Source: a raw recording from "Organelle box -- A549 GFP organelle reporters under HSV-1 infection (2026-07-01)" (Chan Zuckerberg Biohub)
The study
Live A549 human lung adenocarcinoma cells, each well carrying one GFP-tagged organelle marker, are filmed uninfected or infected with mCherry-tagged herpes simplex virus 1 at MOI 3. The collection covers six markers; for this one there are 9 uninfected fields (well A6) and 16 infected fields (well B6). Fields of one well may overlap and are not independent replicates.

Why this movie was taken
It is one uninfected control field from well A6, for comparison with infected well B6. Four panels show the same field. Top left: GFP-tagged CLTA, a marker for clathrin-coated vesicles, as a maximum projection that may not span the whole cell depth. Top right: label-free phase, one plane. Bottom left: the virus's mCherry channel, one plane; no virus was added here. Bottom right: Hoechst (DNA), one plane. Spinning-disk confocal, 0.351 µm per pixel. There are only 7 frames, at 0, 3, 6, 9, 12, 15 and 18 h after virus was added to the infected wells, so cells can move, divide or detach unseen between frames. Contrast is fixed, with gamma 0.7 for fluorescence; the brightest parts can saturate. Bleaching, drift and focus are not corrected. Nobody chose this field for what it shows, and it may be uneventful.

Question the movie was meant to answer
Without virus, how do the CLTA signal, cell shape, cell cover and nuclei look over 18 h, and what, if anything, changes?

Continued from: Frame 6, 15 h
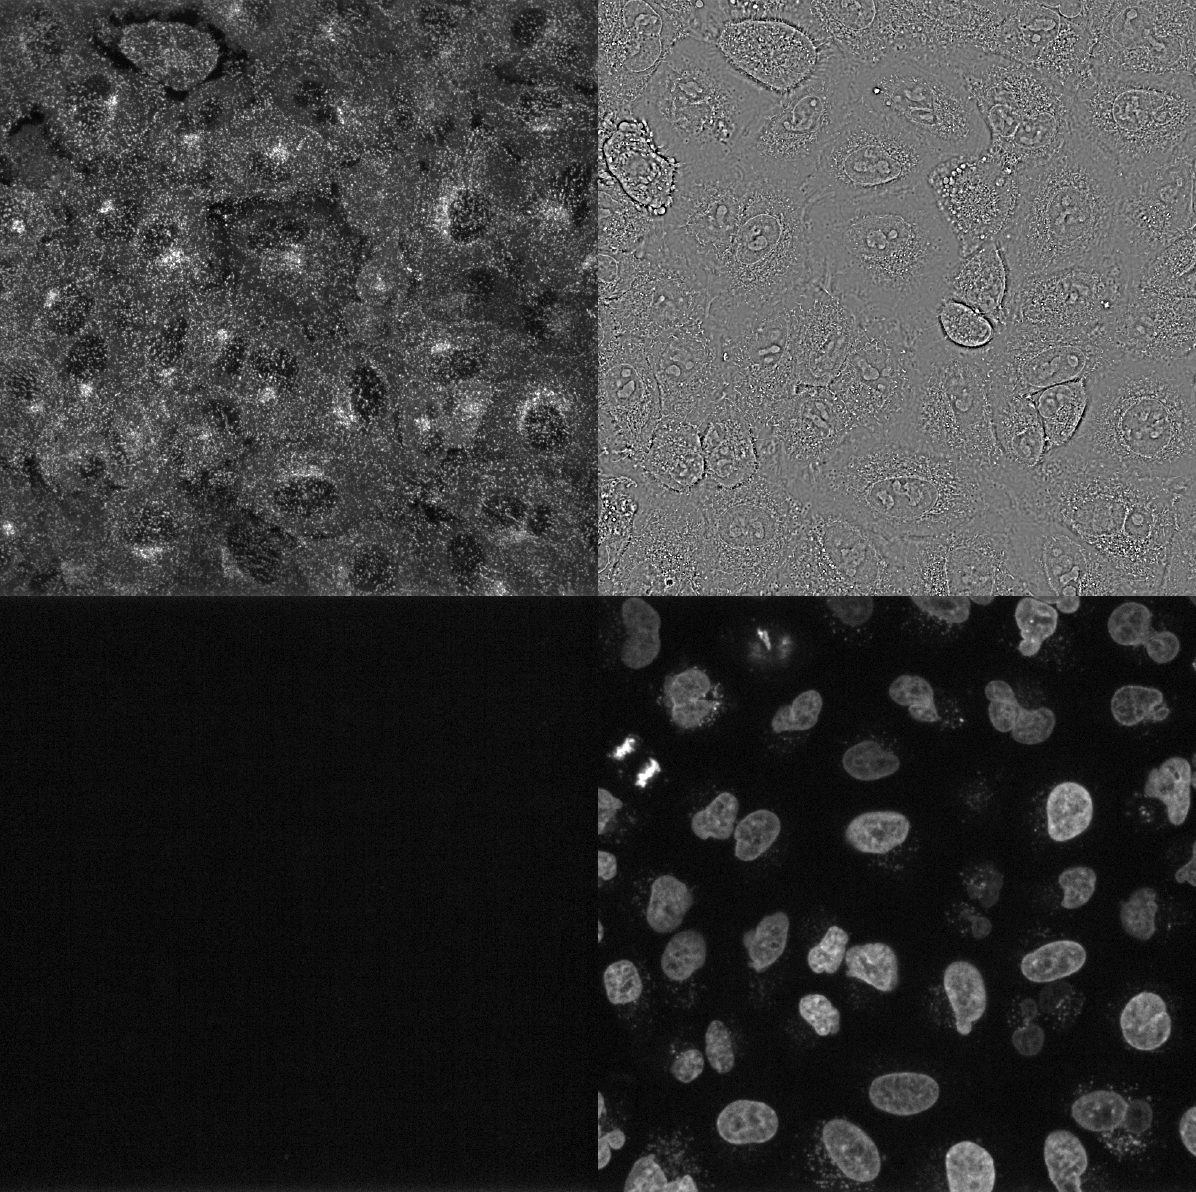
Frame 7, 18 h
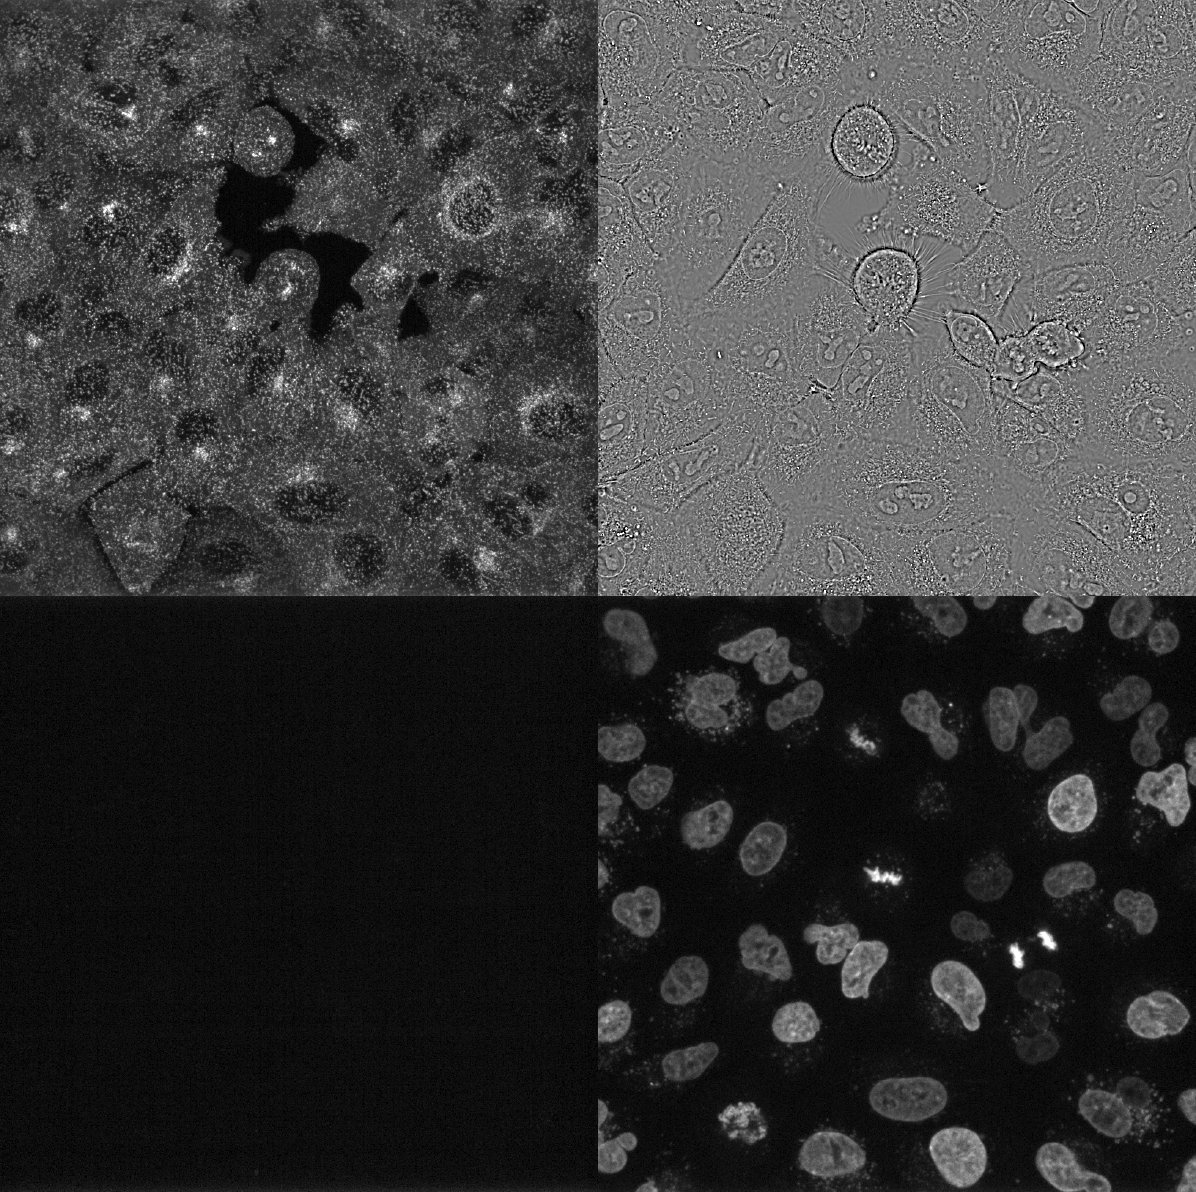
Division continues in the crowded sheet, so confluence has not stopped the cycle by 18 h. Two neighbouring central cells, flat with oval nuclei at 15 h, have rounded around metaphase plates. Their contraction has reopened bare gaps spanned by retraction fibres, about 3% of the field, probably temporarily, since earlier dividing cells respread. To their lower right, another cell is in late anaphase or telophase, with separated chromosome sets and a constricted waist. A broad cell at the lower left has condensed, threadlike chromatin and no distinct nucleoli, consistent with late prophase or prometaphase.

Both mitoses from 15 h have yielded paired interphase nuclei in flattened daughters. One upper daughter has a small satellite, probably a micronucleus. Its mother already carried one from 0 to 12 h, so it may be inherited and is weak evidence for misaligned chromosomes.

Interphase cells keep CLTA puncta and juxtanuclear patches. Both metaphase cells carry two CLTA foci, one on each side of the plate and 8 to 9 µm apart, where spindle poles would lie: perhaps spindle clathrin, or membrane gathered at the poles. The body without a visible nucleus persists, now flatter. mCherry stays empty: rounding and transient gaps are normal here without virus.

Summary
These A549 cells behave as a motile, proliferating epithelium: they crawl into free substrate, and division then adds cells to the sheet. Clathrin, reported by CLTA, keeps two pools throughout, puncta across the cell and patches beside nuclei that probably mark TGN and endosomes. From 0 to 6 h cells spread and bridged bare areas (31 to 11% of the field), and irregular nuclei changed shape without visible mitosis. By 9 h the isolated cell had flattened and nearly joined the sheet, while two neighbours contracted around condensed chromosomes, leaving retraction fibres. By 12 h both had probably divided, and respreading closed their gap. At 15 h less than 1% was bare, with one metaphase and one anaphase, and paired smaller nuclei implied divisions missed between frames. At 18 h two metaphases, one late anaphase or telophase and one probable late prophase or prometaphase coincided, and contraction reopened gaps (about 3%). Nuclei rose from roughly 30 to 50, some of which may reflect migration into the field.

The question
For cell shape, cover and nuclei, this field answers clearly. Uninfected cells flatten and close most bare substrate (0 to 15 h), round up fully only where mitosis is the likely cause (9 to 18 h), and then respread. Lobed nuclei and apparent micronuclei are present from 0 h. No clear cell death appears, although one vacuolated body without a visible nucleus is present at 15 and 18 h. Typical Hoechst brightness per nucleus falls by roughly 40%, but two nuclei followed without division show no steady fall, so dilution by division may contribute more than bleaching. CLTA is largely steady: its mean over cells stays within about 10%, and puncta density hardly changes. Bright patches shrink from about 5 to 2% of cell area, mostly by 12 h; spreading, crowding or focus could contribute. Some mitotic cells replace the patch with paired foci beside the plate; others show neither. Vesicle turnover remains unresolved. mCherry stays empty. Two other uninfected fields of this well also fill most bare substrate and contain mitoses, but fields of one well are not independent.

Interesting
1. Two cells with dim nuclei at 0 h apparently gave rise to dim descendants by 12 to 15 h. This could mean heritable Hoechst efflux, for example through ABCG2: other work finds a dye-excluding A549 subpopulation enriched in it [PMC2234429, PMC6000669]. Dimness beside sharp neighbours makes poor retention moderately likely; lineage is inferred. A two-nucleus cell at the lower right lost about half its Hoechst signal from 3 to 12 h without dividing, as cell-specific dye loss would predict, yet its two nuclei differ in brightness, so DNA content or focus also matters. Test with an efflux inhibitor, a second DNA dye and z-stacks.

2. CLTA forms a ring or broad crescent around two large nuclei at 15 and 18 h instead of a compact patch. Golgi unlinking in G2 could do this, but the once-isolated cell already had the crescent at 9 h, when it flattened, and had not entered mitosis nine hours later, so cell geometry is the simpler reading. Confidence is low. Test with a FUCCI cell-cycle reporter and Golgi and endosome markers.

3. No mitoses are evident here at 0 to 6 h, but every later frame has some, including neighbouring pairs at 9 and 18 h. Two other uninfected fields of this well show none at 0 and 3 h but one metaphase each at 6 h, so any lull probably ends by then. Recovery from plating or handling, sister-cell synchrony or chance could explain this. Confidence is low given few cells. Test by tracking every 5 to 10 minutes from plating across independent wells.

